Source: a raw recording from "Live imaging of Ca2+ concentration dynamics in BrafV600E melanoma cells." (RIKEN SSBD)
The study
The authors ask what triggers Ca2+ transients in mouse tumour cells, used as a proxy for prostaglandin E2 secretion. The archive holds intravital, cultured-cell and whole-mouse recordings.

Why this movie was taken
It is one of a set of 3-minute recordings from six dishes of parental or Tbxa2r-knockout (no thromboxane A2 receptor) melanoma cells, filmed in sequence as medium and then receptor agonists were added. Here serum-starved parental BrafV600E cells expressing GCaMP6s receive 10 nM I-BOP, a thromboxane A2 receptor agonist. The time of addition is not recorded (inferred: around the start); medium only was filmed about 4 min earlier, with no washout recorded. Wide-field, 40x, 19 frames about 10 s apart (4 s exposure), 0 to 180 s, 0.568 µm per pixel. Left: GCaMP6s in grey, brighter when cytosolic Ca2+ rises, gamma 0.7. Right: dF/F, black (0) through red and yellow to white (1 or more). F is each pixel's 20th percentile over the movie; field-wide brightness changes were subtracted. Movement and focus shifts also appear in dF/F, and a rise lasting the whole movie does not. Frames are binned and lightly smoothed; brief events may be missed.

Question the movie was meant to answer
Does cytosolic Ca2+ in parental melanoma cells change with 10 nM I-BOP, and if so, when and in which cells?

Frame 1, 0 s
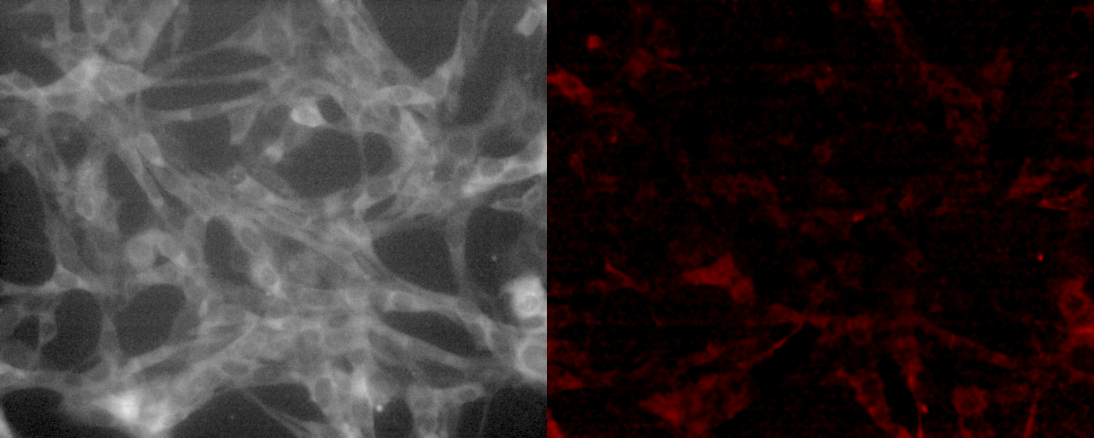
These BrafV600E melanoma cells have joined into a network of overlapping, spindle-shaped bodies and long processes, with cell-free gaps between the strands. GCaMP6s fills their cytoplasm and leaves many nuclei as darker ovals, so its brightness reflects cytosolic Ca2+, but also how much sensor each cell carries and how thick it is; the few bright, rounded cells need not be high in Ca2+.

Resting cells keep cytosolic Ca2+ near 100 nM by pumping it into the ER and out across the plasma membrane. In other cells, the thromboxane A2 receptor couples through Gq to phospholipase C; IP3 then opens ER channels, and store-operated entry can prolong the rise. Ca2+ also brings cytosolic phospholipase A2 to membranes to free arachidonic acid, the precursor of PGE2, hence the proxy. I-BOP binds this receptor at nanomolar levels, so 10 nM tests whether parental cells carry a working pathway.

At this moment most cells sit close to their own low baseline. One spread, triangular cell and its neighbour are modestly raised across their bodies, perhaps a small spontaneous transient or the tail of an earlier one. Thin raised edges along processes more likely reflect movement. No network-wide response is visible, although if agonist is already present, a sustained rise would be hidden in dF/F.

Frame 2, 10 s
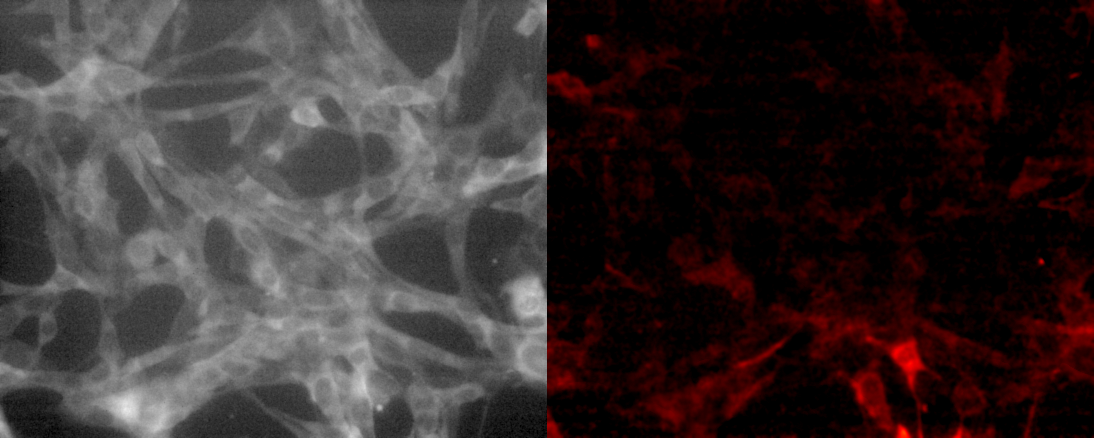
A few neighbouring cells have raised cytosolic Ca2+ together while most of the network stays near baseline. The clearest is an angular cell in the lower part of the network: within one 10 s interval its GCaMP6s signal climbs by roughly a third over baseline, through the cell body and into its tapering processes. That filled shape, with the cell's outline barely moved, fits a whole-cell Ca2+ rise better than a shifting edge. Another cell, cut off by the lower border of the field, rises just as strongly. An elongated neighbour rises about half as much, more along one side than over its nucleus.

These three lie within roughly 40 µm of each other and rise in the same frame, so a local trigger or a signal passed between neighbours is plausible. ER release through IP3 receptors, perhaps with Ca2+ entry, could produce the rises. If I-BOP has just arrived, the patchiness could reflect uneven delivery or differing receptor levels; coincident spontaneous transients would look similar. The earlier triangular cell remains modestly raised, so its signal is not a momentary flicker.

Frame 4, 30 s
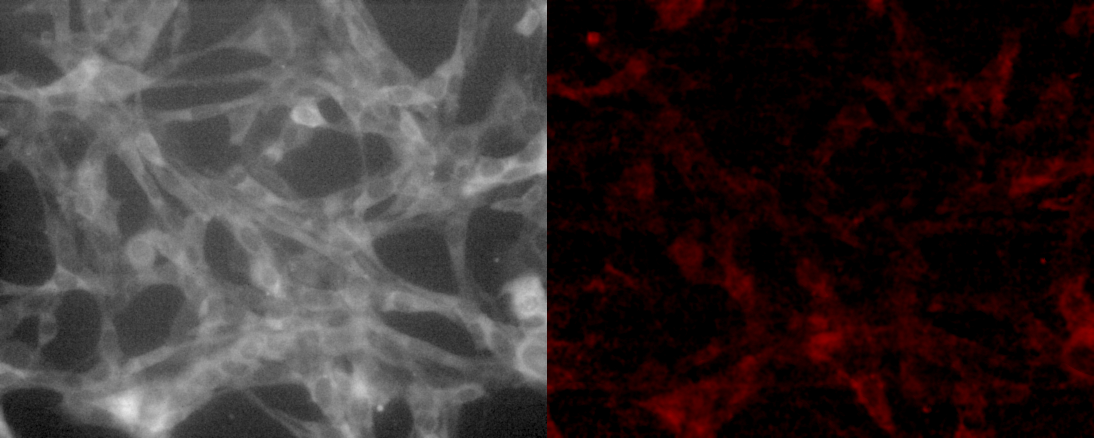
The angular cell is already clearing its Ca2+ load: its GCaMP6s signal has lost most of the rise at 20 s and is near baseline at 30 s, so this was a short transient without a lasting plateau. The cell at the lower border falls in step with it. SERCA pumps returning Ca2+ to the ER and plasma-membrane extrusion probably did this, with little sustained entry. Their elongated neighbour recovers more slowly, still raised at 20 s and fainter by 30 s, so these cells differ in how long they release or how fast they clear. The triangular cell's body has also mostly faded, but the cell beside it stays raised.

Meanwhile a small group in the dense strand nearby rises by about 15% at 20 s and stays raised through 30 s, and the bright, thick lower-left cluster reaches a weaker peak at 20 s. Low, slow Ca2+ rises could explain both, but cells overlap there and a slight shift in focus could contribute.

The network as a whole still shows no synchronous surge. One local group rose together at 10 s, and other cells followed at their own times, which fits spontaneous or locally shared activity at least as well as a common response to I-BOP.

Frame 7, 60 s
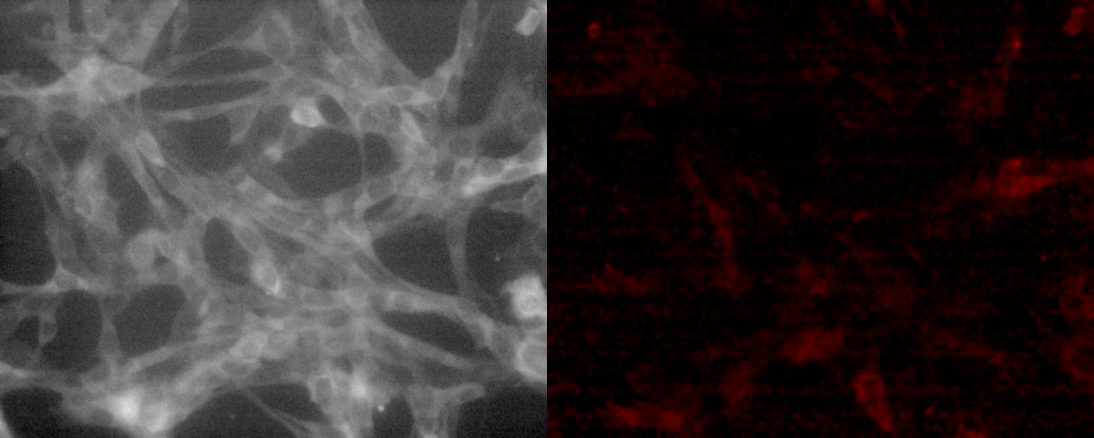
The network is settling back toward baseline, although single cells still make small, separate Ca2+ rises and no new strong transient starts. The group in the dense strand loses much of its weak rise, while signal at 50 to 60 s lies mainly over an adjoining cell with a visible dark nucleus. Activity there has probably passed from one cell to the next rather than lingering in one, although overlapping cells that shift slightly could look alike.

The elongated cell from the 10 s group, nearly recovered at 40 s, rises again at 50 and 60 s to about half its first peak. The same cell reloading its cytoplasm suggests repeated release, as in IP3-driven oscillations. The triangular cell's neighbour, raised since the start, peaks at 40 s and fades by 60 s. Spindle-shaped cells near the right-hand gaps brighten further and stay raised, and a thin process in the upper-right strand peaks at 50 s, so neighbouring regions are not in step.

Gq signalling through the thromboxane receptor would usually produce a sharp release within tens of seconds of agonist arrival. If I-BOP was present from the start, no such shared release is visible in the first minute; late addition, or a sustained rise hidden by the baseline, remains possible.

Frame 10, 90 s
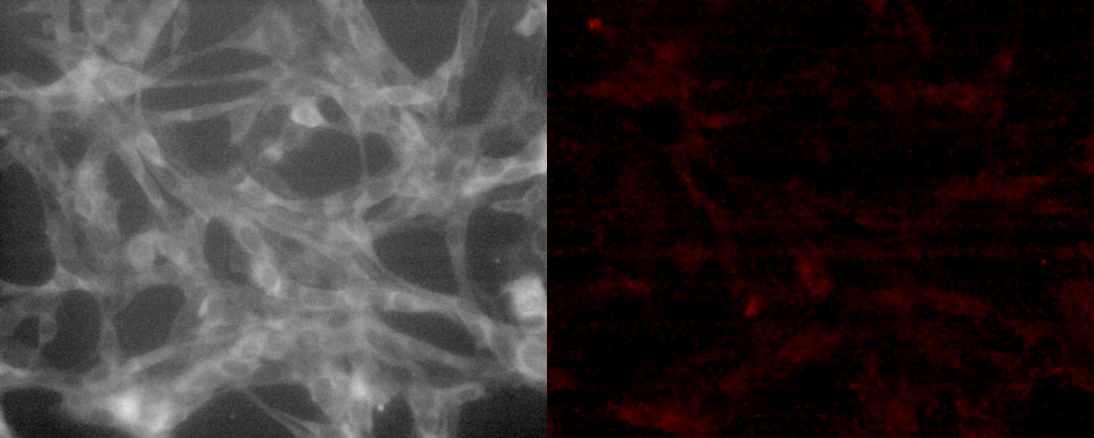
The cells that were raised at 60 s are clearing their Ca2+, and no shared response replaces them. The elongated cell near the lower border holds its second, smaller rise at 70 s and is close to baseline by 80 s. Its signal surrounds a darker nucleus and tapers into a process, as expected if cytoplasmic Ca2+ rose. Two rises about a minute apart in one cell fit repeated release better than a single slow decay. The spindle cells near the right-hand gaps fade more gradually through 90 s, so their rise was also transient. The dense-strand patch weakens after 70 s, leaving only diffuse signal. Pumping into the ER and out of the cell probably outpaces any remaining release or entry.

Beside a gap in the lower-left network, a small spot brightens at 80 s and remains at 90 s. It could be Ca2+ confined to a process or a small movement; the thin lines leading toward it at 80 s favour some movement.

Halfway through, these weak, staggered rises still give no clear sign of an I-BOP response.

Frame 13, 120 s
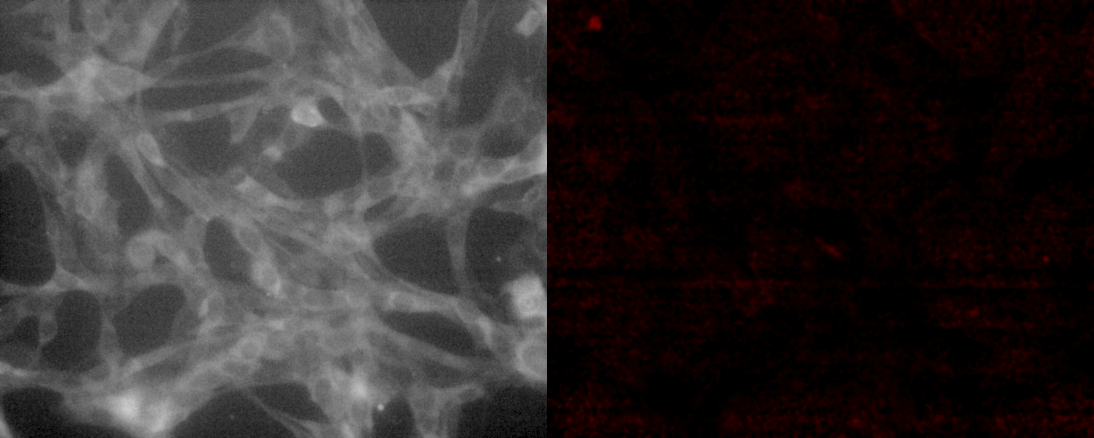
The network has now gone quiet: the remaining weak Ca2+ elevations are no longer detectable by about 110 s, and no whole-cell transient starts by 120 s. In the upper-left strands, a bright, broad cell and the slanting process below it still carry a faint rise at 90 s. By 100 s only patches remain near where their processes meet, and these are gone 10 s later. SERCA and plasma-membrane pumps could return several cells to rest this way. However, cell fluorescence across the whole field falls together by about a tenth between 90 and 120 s, so a focus or illumination change, or a small shared Ca2+ fall, could hide or mimic clearance.

The small spot beside the lower-left gap fades over the same interval without spreading into a cell body, so it gives no evidence of a propagating Ca2+ wave. The compact spot that persists near the upper-left corner lies on a small, rounded, bleb-like body in a cell-free gap. It marks where that body now lies more than a Ca2+ rise.

Any I-BOP response arriving in this window is therefore below what these frames resolve. The quiet cells are at their own low baselines, which does not establish their absolute Ca2+ level.

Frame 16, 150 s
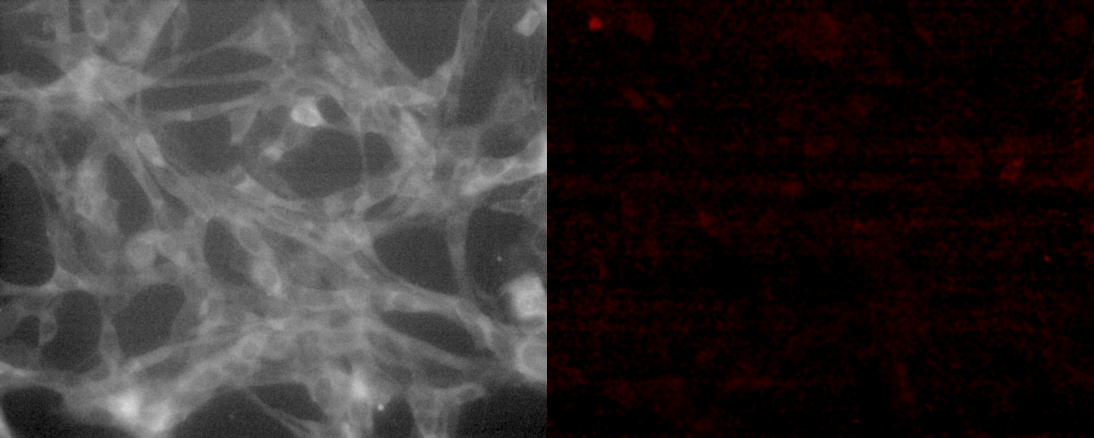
The network stays quiet: most cells hold cytosolic Ca2+ near their own baselines, and none starts a strong whole-cell transient. Only local rises of about 5% appear. A patch at the edge of the large central gap is slightly raised at 130 and 140 s and weaker by 150 s. One of the spindle cells toward the right-hand gaps, which rose between 40 and 70 s, brightens again from 140 to 150 s, while a faint patch also appears beside the persistent compact spot in the upper-left corner.

These could be small ER releases balanced quickly by pumping, but they are faint enough that slight movement of overlapping cells is equally plausible. The broad horizontal bands cross cells and empty gaps alike, so they are camera noise, not a low network-wide rise.

Gq-driven release in other cells usually lasts many seconds, so a strong, shared one should span a frame here. The sensor would not stretch a briefer event across the 10 s interval, because GCaMP6-type sensors lose Ca2+ at about 1 to 5 per second (PMC5138832). If I-BOP reached the cells, they responded very weakly, very briefly or with a sustained rise hidden in the baseline.

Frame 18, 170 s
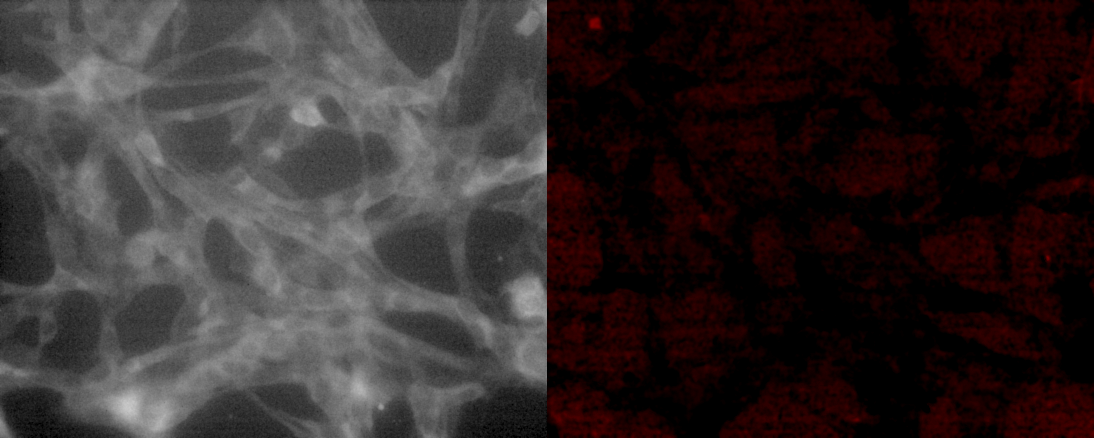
The cells still show no shared Ca2+ rise as the recording nears its end. The small elevation in the strand toward the right-hand gaps is gone by 160 s, so it was brief. A curved patch at the edge of the central gap is raised at 160 s and no longer distinct at 170 s; local release followed by rapid pumping could do this, but so could a shift of that thin edge.

The widespread rise at 170 s is not a late I-BOP response: it fills the cell-free gaps, where there is no cytoplasm, and spares most cell strands. The gaps do not brighten in the direct fluorescence. Instead, the cells dim by about a tenth from 150 s, and subtracting that field-wide fall makes the gaps appear raised. Fine cell outlines lose more contrast than broad strands, so defocus contributes, but dimmer illumination or a small shared Ca2+ fall could add to it and cannot be separated. A weak rise could be masked. The case against a strong, shared transient therefore rests mainly on the earlier, sharper frames.

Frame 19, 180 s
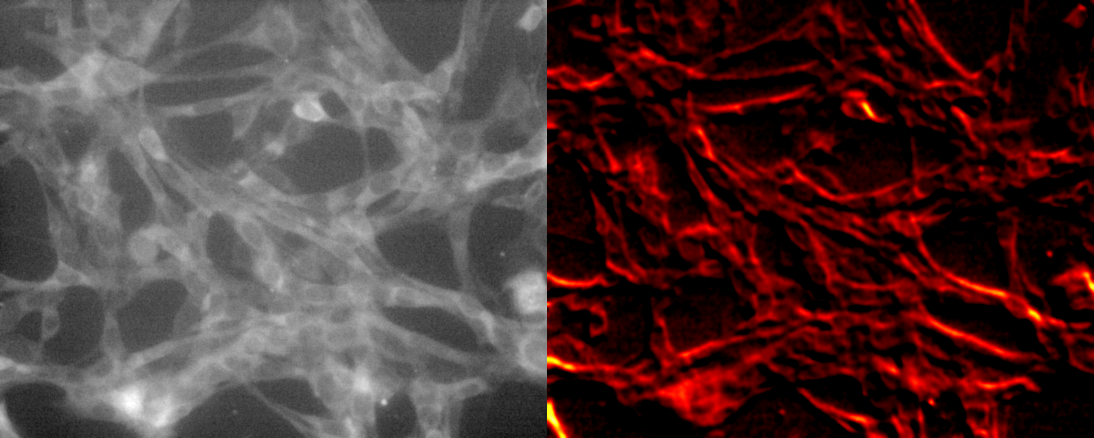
The cells show no shared Ca2+ transient that can be trusted at the end of the recording; the network has moved and returned to sharper focus. The signal lines one side of processes and gap borders, leaving the opposite sides dark, and cells and isolated specks in the gaps shift together by about 3 µm. Cells contracting or migrating would not carry everything equally, so the dish or stage probably moved. The cells also brighten together by about a quarter from 170 s, and the empty gaps brighten too. Refocusing or a change in illumination fits this better than Ca2+ alone, although a small shared rise cannot be excluded. In the bright, thick lower-left cluster, a rise of about 10% remains after allowing for the displacement; focus through that thick cluster, or some Ca2+, could cause it.

Across the movie, a few cells make small transients, mostly in the first 90 s and mostly out of step apart from one local group at 10 s, with no strong common release. I-BOP may have engaged too little receptor or Gq signalling, or produced a sustained rise hidden by the baseline. Attributing the scattered events to I-BOP requires the medium-only and knockout recordings.

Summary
These BrafV600E melanoma cells keep cytosolic Ca2+ low by pumping it into the ER and out of the cell. In other cells, the thromboxane receptor acts through Gq and IP3 to release it (PMC13039517), and Ca2+ helps activate the phospholipase that frees the PGE2 precursor (PMC10945702). GCaMP6s reports only the Ca2+ step.

At 0 s a triangular cell and its neighbour are modestly raised. At 10 s an angular cell and a cell at the lower border rise by about a third, together with a weaker elongated neighbour. The first two have mostly recovered by 20 s; the elongated cell takes until about 40 s and rises again, more weakly, at 50 to 70 s. Low rises in the dense strand and near the right-hand gaps last longer, fading between about 60 and 90 s. Apart from the local group at 10 s, cells load and clear Ca2+ out of step. Cell fluorescence across the field is highest at 20 to 40 s, dips after 90 s and partly recovers by 150 s; focus, illumination or a small Ca2+ change could do this. No network-wide surge appears. The changes at 170 and 180 s mainly reflect dimming with defocus, then a shift of about 3 µm with refocusing or brighter light.

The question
Partly answered. Cytosolic Ca2+ does change in a few parental cells, most clearly in three neighbours at 10 s and in scattered cells through about 90 s, but the movie does not show that 10 nM I-BOP caused it. The frames from 0 to 150 s show no strong, synchronous transient, whereas 170 and 180 s cannot be used. In the medium-only recording of this dish, many cells rise modestly and slowly, mostly in its second half, so weak rises do not need I-BOP, although no whole cell there makes a rise as sharp as the angular cell's. An isolated sharp rise also occurs in a dish lacking the receptor, at 500 nM I-BOP. The other two parental dishes at 10 nM show no shared surge either, though in one an isolated cell or cluster rises strongly. Cell brightness at 150 s is close to that at the end of the medium-only recording, which argues against a large sustained rise, allowing for focus differences. A weak or very brief response could still be missed, and the addition time is needed.

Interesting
Neighbouring cells that rise together recover differently: most of the angular cell's rise is gone in 10 s, whereas the elongated cell takes about 30 s and then rises again. They may differ in ER release, pumping or Ca2+ entry, and the second rise hints at oscillation. I am moderately sure of the difference, but not its cause. Faster imaging with SERCA or store-operated-entry inhibitors would test it.

The faint early elevation rises slightly to 20 s, then declines across many strands. Steady bleaching does not fit, because brightness first rises and partly returns at 150 s. It could be activity continuing from the medium-only period, a response to fluid addition, a weak agonist response or focus drift, so confidence is low. A ratiometric sensor, a vehicle addition and a recorded pre-addition baseline would separate these.

A process beside the lower-left gap brightens locally at 80 to 90 s and fades by about 120 s without filling a cell body. It may hold a confined Ca2+ microdomain, or may simply have thickened or moved. Confidence is low; imaging with a Ca2+-insensitive membrane or cytoplasmic marker would tell. Such confined signals could matter if PGE2 synthesis is switched on locally.

